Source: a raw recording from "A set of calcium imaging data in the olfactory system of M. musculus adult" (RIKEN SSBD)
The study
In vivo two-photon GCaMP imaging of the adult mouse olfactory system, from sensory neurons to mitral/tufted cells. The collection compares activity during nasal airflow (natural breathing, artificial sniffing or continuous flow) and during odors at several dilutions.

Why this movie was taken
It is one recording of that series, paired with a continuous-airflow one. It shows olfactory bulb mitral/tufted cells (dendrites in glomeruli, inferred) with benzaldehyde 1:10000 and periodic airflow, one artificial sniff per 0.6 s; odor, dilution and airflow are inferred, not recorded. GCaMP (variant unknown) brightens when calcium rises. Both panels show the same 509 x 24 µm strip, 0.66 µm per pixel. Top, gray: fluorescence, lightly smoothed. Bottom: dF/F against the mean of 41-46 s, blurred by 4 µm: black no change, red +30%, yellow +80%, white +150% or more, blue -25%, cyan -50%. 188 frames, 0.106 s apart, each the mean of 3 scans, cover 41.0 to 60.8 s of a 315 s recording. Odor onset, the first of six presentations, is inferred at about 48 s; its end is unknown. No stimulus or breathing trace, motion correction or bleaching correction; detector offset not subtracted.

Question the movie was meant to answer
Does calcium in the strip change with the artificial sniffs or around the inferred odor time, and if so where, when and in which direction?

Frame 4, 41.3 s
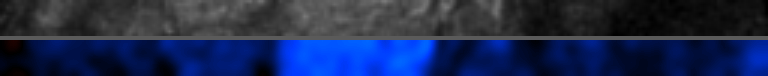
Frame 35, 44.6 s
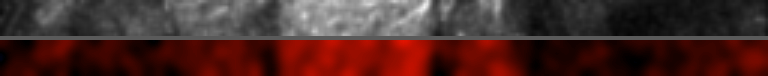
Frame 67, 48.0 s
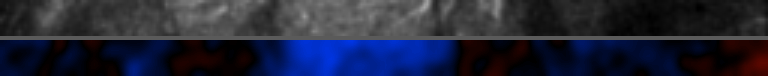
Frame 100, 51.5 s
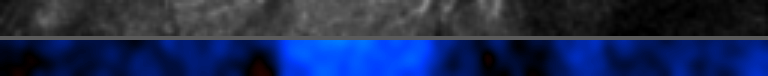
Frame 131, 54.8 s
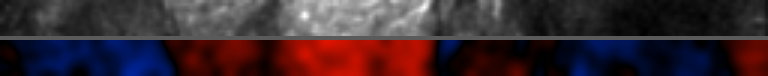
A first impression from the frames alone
Odor suppression follows the strength of airflow drive rather than distance from excited glomeruli. Seen: during the odor the middle glomerulus is strongly lowered, while the preceding domain, lying between it and the strongly excited outer flank, stays near baseline (49.5, 50.0 s). From the notes: the far-end domain falls by about 9%, and airflow rhythm is strongest in the middle, then the far-end, then the preceding domain. The suppression follows the same order. Inference: odor may mainly remove airflow-driven excitation, by presynaptic inhibition, receptor antagonism or changed input, instead of adding inhibition that spreads evenly to neighbours. Only three domains and one presentation support this, and light scattered from the excited outer flank could hide a small dip in the preceding domain.

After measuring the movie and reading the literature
Odor quiets the most airflow-driven smell-map domain most
In one odor presentation, the smell-map domain most strongly driven by air pulses dimmed most and lost most of its rhythm, but one of the three domains compared kept its full rhythm, so no rule linking airflow drive to suppression is established.

What stands against the claim comes first. It rests on 3 domains in 1 presentation. All three border an excited domain, so "rather than distance" cannot be tested here, and one of the three contradicts a rule based on drive strength alone.

The order the reader saw is present in the movie's dF/F. Before odor the airflow rhythm is 0.243 in the middle domain, 0.142 at the far end and 0.104 in the preceding domain; during odor (frames 79-89) their means fall by 0.286, 0.060 and 0.026. The order survives window choice and holds in 98% of draws with baseline jitter. It depends partly on units, because detector offset was not subtracted: in gray dF/F the far end has the larger rhythm but smaller dip.

The middle loses 64% of its rhythm and the far end 26%, but the preceding domain has no detectable loss. Scattered light does not explain the spared domain. Hiding an equal loss would need about 23% of the left domain's odor rhythm to spill over, and just beyond that domain's other edge the change is essentially zero. Blur and frame averaging cannot produce it either.

In the two domains that lose rhythm, the mean falls by about 1.8 times the rhythm lost, as removing sniff-driven excitation would predict. Yet preceding dims slightly without losing rhythm, and two dim domains that stay suppressed after odor have ratios of 2.5-4.1, so the ratio is not a general signature.

With continuous airflow the middle dips only 0.054. This fits lost airflow drive, but two of four excited flanks are also about halved, which fits lateral inhibition. Its mean brightness is the same in both movies although odor lowers it far less in continuous flow, which counts against a simple removal of tonic drive.

The record has no paper text; the likely source, Iwata et al. 2017, could not be opened. The nearest opened paper, PMC8059884, already reports that suppressed mitral/tufted calcium usually accompanies reduced glutamate input. Such suppression survives GABA-B block, its detection depends on baseline activity, and it grows with excitation in the field.

Seen: a coupled fall of rhythm and calcium in 2 of 3 domains, once. Untested: cause, mechanism and generality. I put domain-specific loss of airflow-driven excitation at about 45% and lateral inhibition at 35%. A proper test would plot fraction of rhythm lost against suppression over many glomeruli and all six presentations, in sensory axons as well as dendrites.

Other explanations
1. Lateral inhibition from excited neighbours, selective or local (35%). FOR: the middle touches the most excited domain (right flank +1.19, partly saturated) and preceding touches the left one (+0.52); continuous flow lowers these to 0.65 and 0.27 along with the dip. AGAINST: suppression is flat inside the middle (weak, since inhibition can be glomerulus-wide), and the two dim right-hand domains are as excited in continuous flow (0.66, 0.43) without suppressing the far end beside them.
2. Floor effect: only active domains can show dimming (contributes, about 40%; compatible with 1 and the best account). FOR: PMC6597857 says detection of suppression depends on baseline activity. AGAINST as sole cause: preceding lost 0% of a measurable rhythm.
3. Scattered light hiding suppression in preceding (under 5%). Tested: hiding a 64% loss needs about 23% of the left domain's odor rhythm to spill in; on that domain's other side, columns 0-4 change by -0.2 to +0.4 gray units while the domain rises by 45. FOR: within preceding the odor change falls smoothly away from the left flank (rho -0.97), so spill exists at its near edge. Part of the small preceding dip may be spill from the middle.
4. Presynaptic GABA-B inhibition (about 10%, a subtype of the best account). AGAINST: M/T suppressive responses persisted after CGP35348 in PMC8578712.
5. Motion, focus, bleaching (under 3%): sharp borders, immediate recovery, negligible shift.

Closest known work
Nearest: PMC8059884 (opened). Same: M/T suppression in glomeruli explained by reduced excitatory drive. Different: dual glutamate and calcium imaging; the passages read do not compare suppression with sniff amplitude. What is left as new is only an airflow-isolated single example: rhythm lost in two domains and kept in a third.
PMC8578712 (opened): M/T glomerular suppression persists under GABA-B block, eliminated by APV+NBQX.
PMC6597857 (opened): artificial inhalation; detection of suppression depends on baseline activity; single cells.
PMC11908152 (opened): suppression in subsets of M/T glomeruli grows with excitation, benzaldehyde included; supports lateral inhibition.
PMC13116878 (opened): glomerulus-specific basal activity, partly airflow-driven, said to allow graded decreases; no sniff-amplitude test seen.
PMC7335155 (opened): widespread OSN antagonism; inputs, not M/T.
PMC7378796, PMC3027679 (opened): sniff locking and nasal flow, background. Iwata 2017, Inagaki 2020, Economo 2016: citations only, not opened.

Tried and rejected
- Pixel-column correlation of suppression with sniff amplitude (rho -0.88, n=113 columns): rejected, columns of a domain are not independent and the relation is absent within domains.
- Distance to excited area across columns (rho -0.62): rejected for the same reason.
- Regression unmixing of preceding: rejected, neighbours share the sniff rhythm and it predicts -0.126 against -0.031 observed. Replaced by the left-edge spill control.
- The ratio of mean fall to rhythm lost in preceding is undefined (no rhythm lost; spread -53 to 28).
- A constant ratio as a signature of lost drive: not upheld in the dim domains after odor (2.5-4.1).
- Post-odor dimming of those two domains, with rhythm down by 54-64% at first and slow recovery over 10 s, is real but a separate observation.
- Processing: each frame averages 3 scans and dF/F is blurred by 4 um, which smears borders but cannot make a 64% loss across a 90 um domain. Unsubtracted detector offset shrinks dF/F most in dim tissue and can change the far end's rank. The 20 s excerpt is why only one presentation is counted. Gray-panel saturation during odor (up to 32% in a column) affects excited domains only in the ranking used.

